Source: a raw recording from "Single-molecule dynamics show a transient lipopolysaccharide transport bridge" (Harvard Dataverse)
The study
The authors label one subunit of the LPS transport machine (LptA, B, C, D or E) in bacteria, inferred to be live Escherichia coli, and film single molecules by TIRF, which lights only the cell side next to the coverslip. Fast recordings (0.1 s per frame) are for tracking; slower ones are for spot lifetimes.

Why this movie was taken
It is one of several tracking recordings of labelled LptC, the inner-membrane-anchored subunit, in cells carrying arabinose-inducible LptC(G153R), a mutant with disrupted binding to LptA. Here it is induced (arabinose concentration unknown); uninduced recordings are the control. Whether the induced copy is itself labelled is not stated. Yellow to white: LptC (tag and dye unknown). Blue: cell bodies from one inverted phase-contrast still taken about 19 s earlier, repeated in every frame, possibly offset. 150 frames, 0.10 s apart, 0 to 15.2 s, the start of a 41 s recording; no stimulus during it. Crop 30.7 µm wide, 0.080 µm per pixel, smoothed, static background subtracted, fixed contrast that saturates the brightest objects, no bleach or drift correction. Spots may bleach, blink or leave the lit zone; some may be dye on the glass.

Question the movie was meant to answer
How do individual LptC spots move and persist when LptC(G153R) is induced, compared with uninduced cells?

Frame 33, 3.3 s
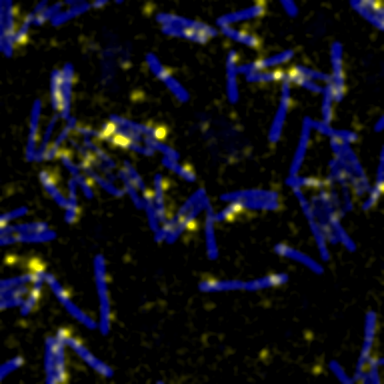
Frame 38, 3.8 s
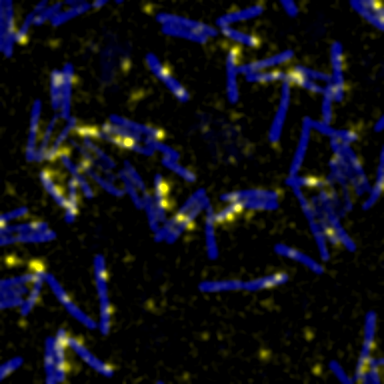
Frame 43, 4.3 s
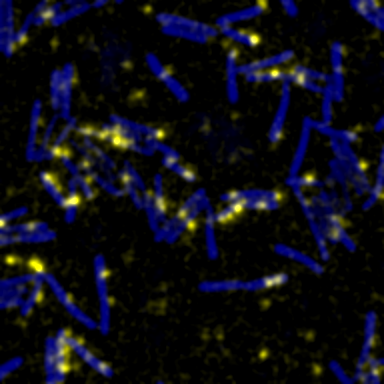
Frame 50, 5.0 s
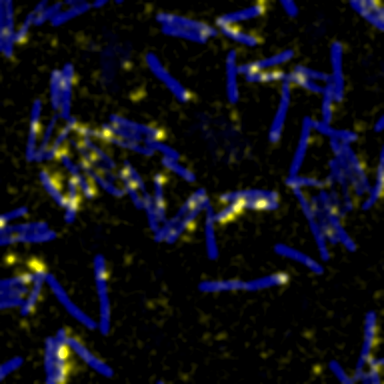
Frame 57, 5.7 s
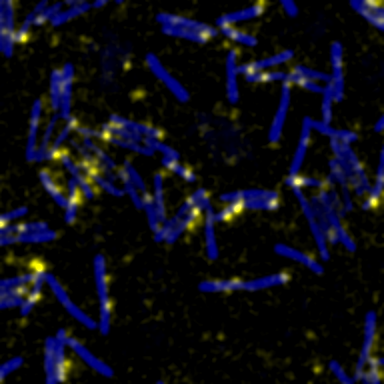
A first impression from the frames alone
LptC run along the cell is too long for the slow diffusion assumed for it. Seen: one LptC spot moves about 1.6 µm away from the base between 3.9 and 5.2 s, in mostly small same-direction steps. Inference: the notes call this slow diffusion, but the recording's mean squared displacement of 0.08-0.10 µm² over 0.4 s would give a typical one-dimensional displacement near 0.55 µm in 1.3 s even if all of that motion lay along the cell. This run is about three times longer. LptC may have a distinct faster or persistent state, perhaps after leaving LptB2FG, or two molecules may have handed over the spot. Against steady directed transport, signal in the same arm shifts back toward the base at about 7.3-8.2 s. Picking the longest run among many spots also exaggerates the contrast.

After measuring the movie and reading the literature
Long LptC run fits ordinary membrane diffusion
One labelled transport protein really does slide about 1.6 µm along a bacterium in 1.3 seconds, but only 11 of 914 tracks moved 1.5 µm or more, no more than random diffusion predicts, so no special fast or directed state is needed.

LptC is held in the inner membrane by one helix and should wander along the cell unless a larger complex grips it. The first reader saw one LptC spot slide along a cell and asked whether it went too far for diffusion.

The slide is real. Between frames 39 and 52 the spot moves 1.58 µm up the arm, with 12 of 13 steps in the same direction. The field does not drift, and a static spot about 1 µm away stays put. Brightness shows no lasting jump. A second dim spot nears the far end only from frame 48 and can confuse at most the last one or two steps.

The inference does not hold. It compared the longest run noticed with the average of all molecules, near-static ones included. I counted runs of at least 1.5 µm in 1.3 s in six movies: 11 of 914 tracks. Simulated diffusion in cell-sized boxes, with exposure blur and localisation error, predicts 15 (9 to 21). In this movie 4 of 227 are seen and about 3 predicted. Borrowing diffusion coefficients from other tracks or movies, to avoid testing tracks with their own values, predicts still more. Rendered spots passed through the same detector and linker give 6 per movie. Very straight runs number 3 of 914, against 5 predicted. Directed runs injected into 2% of simulated tracks would have given about 14.

Some measurements do not fit. The model predicts 115 tracks of at least 1 µm and only 97 are seen. This movie has five tracks with 12 of 13 same-sign steps where about two are expected, though pooling gives 13 against 11. The spot was quieter before the run, and its own diffusion coefficient would give such a run in 2.6% of trials. It is unremarkable only because hundreds of tracks were searched. A state in about 1% of tracks or fewer cannot be excluded.

Long runs occur with induction (9 of 696) and without (2 of 218), too few to compare. Exposure averaging and projection make runs look straighter but cannot produce the distance; choosing by eye produces the contrast.

The typical axis diffusion coefficient, about 0.11 µm²/s, matches CadC, a single-helix E. coli membrane protein, and TatA. Nothing new is left beyond one more protein. Why molecules differ in speed, and whether LptC had left LptB2FG, is untested. The source paper could not be opened. I judge this ordinary diffusion made striking by selection.

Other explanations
(1) Rare directed or persistent LptC state: about 3%. For: 12 of 13 same-direction steps, and a weak excess of such tracks in the main movie. Against: 11 of 914 long runs and 3 of 914 straight runs, no excess over diffusion; autocorrelation not above the null; the kymograph of the arm shows shifts both ways.
(2) A switch to faster diffusion on leaving LptB2FG: about 4% as a needed explanation of this run. For: steps before the run are smaller than during it (0.093 against 0.160 µm rms, but only six steps); D spread 0.02/0.108/0.218 µm²/s at the 10th/50th/90th percentiles, partly sampling error. Against: no excess of long runs. No movie marks LptB2FG, so the link to complex exit is untested.
(3) Handover between two molecules: about 1% for the whole run; possible only for the last one or two steps.
(4) Drift, cell motion or repeated frames: excluded for this run.

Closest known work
Nearest opened: PMC6320335 (passages opened), single-molecule tracking of CadC, a single-helix E. coli inner-membrane protein; mobile D 0.067-0.189 µm²/s, immobile 0.008-0.018. Same: anchor type and D range. Differs: DNA-binding receptor, no run analysis in the passages read. Left as new: nothing beyond one more protein with such diffusion.
PMC6120080 (passages opened): 19 B. subtilis membrane proteins, all with slow and fast populations. Same: heterogeneous diffusion. Differs: organism and proteins.
PMC4276291 (passages opened): TatA-GFP D 0.13 µm²/s in E. coli. Same: magnitude. Differs: value from FRAP, not single-molecule runs.
PMC5852019 (passages opened): TolA tracked by TIRF slows when bridged to the outer membrane. Same: inner-membrane protein with bridge-dependent mobility. Differs: Tol/colicin system.
PMC5147803 (passages opened): TonB confined to about 0.27 µm radius, with simulations including exposure blur. Same: simulation approach. Differs: much tighter confinement than this LptC run.
PMC11898776 (passages opened): only cites the source paper as detecting Lpt bridge formation.

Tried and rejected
Unconfined simulations overpredict long runs (about 9-10 of 1.5 µm or more against 4) and were replaced by a confined version, which still overpredicts moderate runs. A sign-flip null (4.3 against 4) agrees but ignores exposure blur. The count of long tracks varies with threshold and link radius (2-9 of 1.5 µm or more), so absolute counts are soft; the target run is found at every setting. The image-level simulation was run at lower density than the main movie and gives more 1.0 µm tracks (48) than seen (25), so it is a check on order of magnitude, not a fit. The main-movie excess of same-sign tracks was not kept as a finding because it weakens on rerun and pooling. Induced and uninduced mean axis D (0.110-0.136 against 0.153-0.175 µm²/s) was not interpreted: densities and crops differ and there are only two controls. The first manual back-track jumped to the static neighbour before frame 38; the automatic track was used there.

